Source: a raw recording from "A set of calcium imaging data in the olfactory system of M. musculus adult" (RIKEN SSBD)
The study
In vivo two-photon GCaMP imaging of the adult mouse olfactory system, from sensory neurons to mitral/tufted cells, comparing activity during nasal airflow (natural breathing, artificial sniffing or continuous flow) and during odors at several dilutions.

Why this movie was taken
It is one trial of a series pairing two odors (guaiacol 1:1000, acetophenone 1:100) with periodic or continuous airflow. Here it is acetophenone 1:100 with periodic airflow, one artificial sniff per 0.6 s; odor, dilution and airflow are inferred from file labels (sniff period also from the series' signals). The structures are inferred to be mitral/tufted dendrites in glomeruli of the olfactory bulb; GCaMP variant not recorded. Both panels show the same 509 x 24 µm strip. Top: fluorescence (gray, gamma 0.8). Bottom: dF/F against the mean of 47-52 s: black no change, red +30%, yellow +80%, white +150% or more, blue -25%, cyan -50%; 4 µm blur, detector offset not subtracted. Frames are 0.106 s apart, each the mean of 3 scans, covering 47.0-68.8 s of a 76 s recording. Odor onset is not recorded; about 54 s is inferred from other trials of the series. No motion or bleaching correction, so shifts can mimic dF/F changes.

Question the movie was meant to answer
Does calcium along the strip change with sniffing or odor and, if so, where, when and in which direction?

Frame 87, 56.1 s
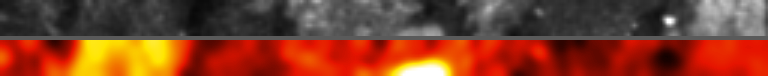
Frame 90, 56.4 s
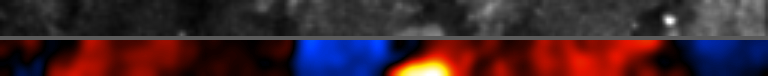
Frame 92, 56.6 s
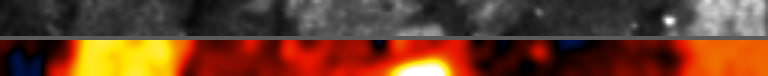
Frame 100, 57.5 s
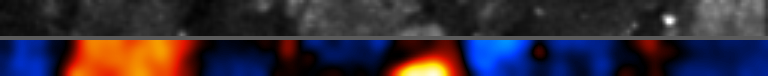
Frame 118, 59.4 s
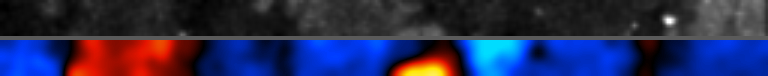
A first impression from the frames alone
The site that loses its odor response last later develops growing pulses, more than 5 s after odor removal. Frames: as the dim stretch fades, raised calcium shrinks into this roughly 25 µm site (56.3-56.9 s), which stays at or slightly above its mean at 57.5-59.4 s while the stretch beside it sinks. From about 65.6 s it pulses, growing to roughly 53-60%, with a core near 80% by 68.2-68.8 s, and brightens in raw fluorescence. It is still growing when the movie ends. The focus's pulses shrink over the same seconds, so one decaying residue cannot explain both simply. Inference: this may be the edge of a separate glomerulus or a subset of tufts. Sensory neurons driven into adaptation or depolarization block could regain firing as residual odor falls, or inhibition could be lifting. Lingering above its surroundings and later rebounding at one site suggests a distinct compartment.

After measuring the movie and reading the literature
Glomerulus falls silent, then pulses after odor ends
In two of two trials in one mouse's olfactory bulb with a strong odor and rhythmic airflow, a small patch responded, faded below its resting level, and then, several seconds after the odor seemed to end, began sniff-timed pulses that grew to about the size of the first response, for a reason these movies cannot settle.

What causes this is untested: no sensory-axon signal, odor trace, dilution series or odor-free trial was available, and the odor's end is inferred from the signals. Everything comes from one patch in one strip.

Strong acetophenone excites the patch, at the strip's upper edge beside the bright spot. The response fades during the odor; about three seconds after its apparent end the patch is 43% below rest and no longer follows the airflow. Then pulses return and grow from 9 to 60%, the last frame (+187%) nearly equaling the first response (+196%). This happened in 2 of 2 periodic acetophenone trials, nearly identically (correlation 0.99 after 61 s). In the one continuous trial the patch rises smoothly to +59%, then returns to rest. In 0 of 3 guaiacol trials does it rebound, though guaiacol excites it.

The data handling could not have produced it. The movie averages three scans to 0.106 s, five to six frames per sniff, enough to follow the pulses; sampling can make single peaks uneven but not a rising mean. I used raw fluorescence, not the color panel, and found no clipping, repeated frames or movement. The excerpt does hide where growth ends, and the strip's edge hides what the patch belongs to.

The first reading is too narrow. Other places fade as late or later, and 13 and 15 of 42 tiles also regain pulses in the two trials. Most only approach their former size; the patch overshoots threefold. A few tiles near the left also pass in one guaiacol trial, so late growth there is not odor specific.

Before odor the patch pulses with the end glomerulus; afterward it lags by 0.20 s. The focus, indifferent to air before odor, also pulses late, and its pulses shrink. I lean toward adapted or blocked input recovering in residual odor, at about 45%. Three results oppose it: with continuous air the focus is below baseline while the patch rises; the late lags stay fixed instead of lengthening as odor clears; and the focus's lag jumps from 0.02 to 0.31 s at offset. Lifting inhibition remains close behind, so the mechanism cannot be told.

The nearest opened paper (PMC3578271) reports offset responses and rebound firing after inhibition in the bulb. What remains is a site first excited, then silenced, returning with growing sniff-timed pulses at a shifted phase. The source paper was not readable and may plot it. I call it a new case of a known kind. Axon imaging, an odor trace and a dilution series would decide.

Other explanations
1. Lifting of bulb inhibition or post-inhibitory rebound (about 35%). For: smooth rise in continuous flow with the focus quiet; delayed phase in several stretches; rebound after odor-inhibition is known. Against: still growing 8 s after offset; the patch was first excited. Guaiacol is no strong test, as it did not suppress the patch.
2. Recovery of sensory input with overshoot, no residual odor (about 15%). For: many tiles regain pulses together. Against: patch lag moves from 0.02 to 0.20 s and amplitude triples.
3. Identity: separate glomerulus or tuft subset of the dim one. Not excluded: they merge at onset; the late map has a border near x 210; the dim stretch, focus, end glomerulus and gap together predict 72% of the patch's late variance, mostly because the dim stretch restarts at the same time. Its different late lag (0.29-0.30 s) argues against optical bleed.
4. Structure sliding into view (under 3%): spot stationary, trials repeat, odor specific.
5. Blood flow, bleaching, display or averaging (under 2%): see full report.

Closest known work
PMC3578271 (opened), nearest: OFF and inhibited responses in juxtaglomerular cells and glomerular regions (2% OFF and 11% inhibited of 91 regions), with rebound firing after odor in 4 of 7 inhibited neurons. Left as new: a site first excited, then silenced, whose sniff-timed pulses grow for seconds after odor at a shifted phase.
PMC8474650 (opened): mitral/tufted output adapts; recovery time stated as open. No growing rebound in the passages read.
PMC8059884 (opened): glutamate input to mitral/tufted cells adapts, is suppressed or outlasts odor, with suppression mostly inherited from input. Matched passages show no delayed re-emergence.
PMC5890244 (opened): acetophenone is an M72 ligand; analysis limited to the first sniff.
PMC11908152 (opened): no match for block, offset or rebound. PMC7335155 (opened): no match for block, offset or rebound.
PMC4585128, PMC4672005 (abstracts only): habituation from reduced peripheral input; adaptation resembles lower concentration.

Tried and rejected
Motion; clipping and repeated frames; simple decaying residue. Uniqueness of the site: rejected, 13 and 15 of 42 tiles also regain pulses. Strict odor specificity of late growth elsewhere: not upheld; 3 of 42 tiles near x 36-60 pass in guaiacol trial 95 (0 of 42 in 96), and x 25-58 rises 8-12% in guaiacol. Falling-concentration latency shift: looked for, absent. Residual odor under continuous flow: not seen at the focus. Ten searches used; two later ones refused.

